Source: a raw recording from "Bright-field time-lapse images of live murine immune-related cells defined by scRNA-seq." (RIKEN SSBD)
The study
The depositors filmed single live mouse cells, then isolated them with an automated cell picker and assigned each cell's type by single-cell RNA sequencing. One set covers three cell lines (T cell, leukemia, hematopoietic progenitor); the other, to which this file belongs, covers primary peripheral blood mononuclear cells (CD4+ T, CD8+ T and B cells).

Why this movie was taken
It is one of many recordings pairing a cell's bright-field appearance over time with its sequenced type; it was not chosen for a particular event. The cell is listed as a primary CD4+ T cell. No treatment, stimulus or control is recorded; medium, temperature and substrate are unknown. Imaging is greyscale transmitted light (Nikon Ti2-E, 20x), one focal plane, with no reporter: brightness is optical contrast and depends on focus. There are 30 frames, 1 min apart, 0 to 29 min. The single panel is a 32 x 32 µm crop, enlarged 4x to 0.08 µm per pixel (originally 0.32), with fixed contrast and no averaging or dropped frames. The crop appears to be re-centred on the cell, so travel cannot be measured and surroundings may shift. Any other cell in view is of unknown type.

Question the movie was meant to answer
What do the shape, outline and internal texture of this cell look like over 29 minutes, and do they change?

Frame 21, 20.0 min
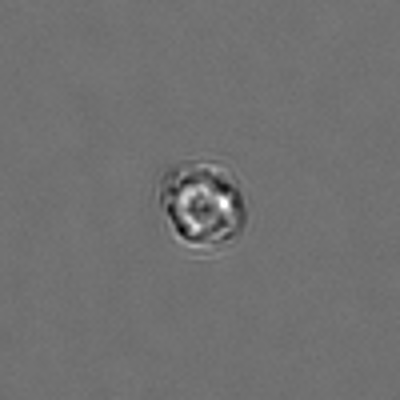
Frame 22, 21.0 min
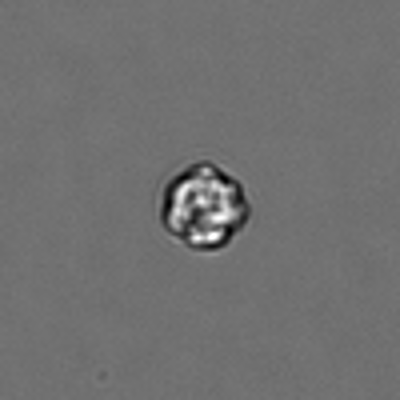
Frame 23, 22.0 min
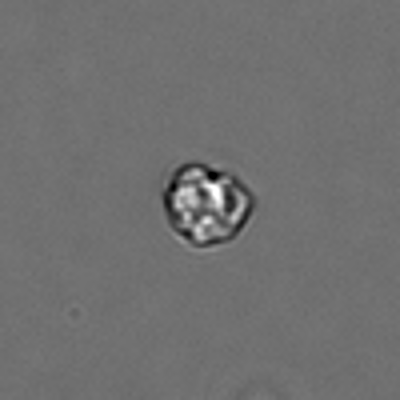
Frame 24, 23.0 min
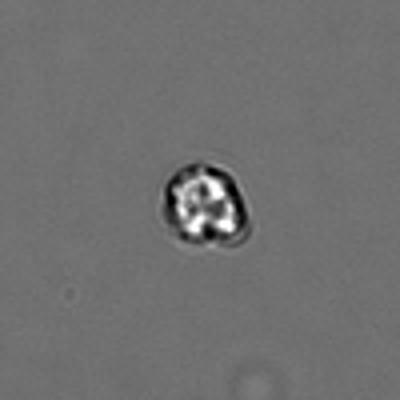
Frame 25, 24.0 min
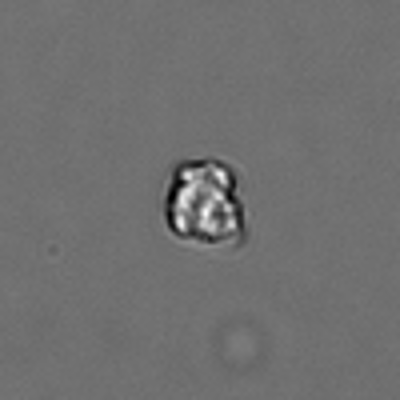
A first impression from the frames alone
The cell may have lost volume even though its projected outline does not shrink. Seen: the cell begins as a disc about 7 µm across, narrows to about 6.2 by 6.7 µm at 24-25 min, and ends as a body about 5 µm across joined to lobes about 4 by 5 µm in total. Inference: if each part is about as deep as it is wide, a 7 µm sphere holds about 180 µm³, whereas the final parts sum to roughly 110-120 µm³. The notes rejected shrinkage because projected area was slightly larger at the end, but splitting into smaller rounded parts can preserve area while volume falls. The stronger refraction from about 18 to 28 min also fits denser contents. Known: volume loss with blebbing is a common early feature of apoptosis. Cell depth is not measured, so the loss is a hypothesis.

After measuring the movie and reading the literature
Lobed T cell: shrinkage possible, not shown
In one filmed white blood cell that changed from a smooth ball into a body with lobes, the flat outline fits anything from no loss of volume to a loss of nearly a third, so the suspected shrinkage cannot be settled from this movie.

The test that would decide this, a measurement of cell depth or mass, cannot be made: the movie has one focal plane, one cell and no death marker. The claim kept is narrow. In 1 of 1 cell the shape changed, the outline area stayed nearly constant, and volume cannot be fixed better than about 0 to -30%.

The cell starts as a smooth disc, roughens from 15 min and ends as a body about 4.9 µm wide joined to lobes. None of five other movies, viewed in all frames, does this. Traced area goes from 38.8±1.1 to 36.4±2.2 µm². If each part is as deep as it is wide, apparent volume falls from 169 to 134 µm³. All 27 trace settings give a fall (ratio 0.69-0.86), none as large as the proposed 0.61. Against this, 3 of 3 contrast-threshold masks give a rise, although they miss parts of the pale early cell.

Projection could have produced much of the fall. Lobes above or below the body are hidden, so simulated cells with unchanged volume appear about 10% smaller. With contour error, unchanged cells reach the observed value in 5-18% of cases, depending on how many late frames count as independent; without contour error, in about 1% or less. A true loss near 11% fits best among the values tried, and 39% fits poorly. Keeping the volume needs a mean depth of 4.2-5.0 µm, near the starting 4.4-4.7. Tracing alone can also mislead: a motile CD4+ cell swings by 16% against 24% here, and a round cell gave a false 30% fall.

The supporting argument from stronger refraction does not hold. Contrast rises until frame 29, then drops in frame 30, where the body interior matches the early cell (20 against 21-27). A B cell with unchanged shape also gains contrast. Focus or height in the medium can explain this, though the focus match is approximate.

Apoptotic blebbing is the likely setting by shape alone; the cause is untested, and T cells can bleb without dying. Volume loss with blebbing is established in apoptosis, with conflicting reports on water content. The nearest paper opened, PMC7644884, already warns that size loss may be fragmentation and that bright-field borders only suggest dehydration. The record is silent and no paper was found. At most, the timing of a modest loss in this one primary cell would be new, and it is not established.

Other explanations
1) Real volume loss of more than 10%: for, 27 of 27 edge-trace settings fall, larger than in the round control, expected in apoptosis; against, no depth, 3 of 3 threshold masks rise, a living control swings 16%, a round control gave a false 30%. About 50%.
2) Volume unchanged within 10%, lobes lying above or below the body: for, the required mean depth is unchanged, overlap of lobes and body seen in frames 26-29, simulations allow it; against, the low values persist over seven frames. About 40%.
3) Volume rose (swelling blebs): a review describes a bleb stage with temporary volume rise; against, no outline growth in the edge trace. About 10%.
Denser contents from stronger refraction: rejected as evidence, because contrast reverses in one minute and rises in a shape-stable B cell. This does not exclude densification; the focus match is approximate (halo 16 in frame 30, 5-10 in frames 1-8). Loss by detached fragments: no large released body was seen; the faint round object below the cell appears from about 22 min, is of unknown origin, and was not tracked. Living bleb motility: possible, since T cells with a weakened cortex bleb.

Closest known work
Nearest: PMC7644884 (opened, passages read): size decrease in apoptosis may be dehydration or fragmentation, and prominent bright-field borders suggest but do not establish dehydration. Same inference and same caveat; differs in that it is a model and review with measurements elsewhere. 
PMC7723978 (opened): review; shrinkage and blebbing as hallmarks of apoptosis, including thymocytes and Jurkat; cites HeLa blebbing with temporary volume rise, then a 40% loss.
PMC3901126 (opened): mean cell volume decrease in staurosporine-treated mouse B lymphoma cells; population measurement.
PMC4807926 (opened): HeLa; water content 10-15% higher in apoptotic compartments; conflicting evidence on dehydration.
PMC11174527 (opened): 3D tomography of fixed dying neuroblastoma cells; the kind of measurement missing here.
PMC7028084 (opened): non-apoptotic blebbing in mouse T cells with reduced Arp3.
Left as new: at most the timing of a modest loss relative to lobe formation in one unstimulated primary CD4+ T cell, which is not established.

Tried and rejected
Threshold and local-rms masks: contrast-biased, missing parts of pale early frames. Contrast as a density proxy: fails the focus control. First simulation: body about 6 µm, larger than in frame 30, with only 2-7% of unchanged cells as low as observed; replaced by a fixed 4.9 µm body and then contour error and fewer independent views. plate4_3 late volumes: mistraced. Temporal averaging or dropped frames: none according to the record. Four-fold enlargement adds no resolution: one native pixel is 0.32 µm.

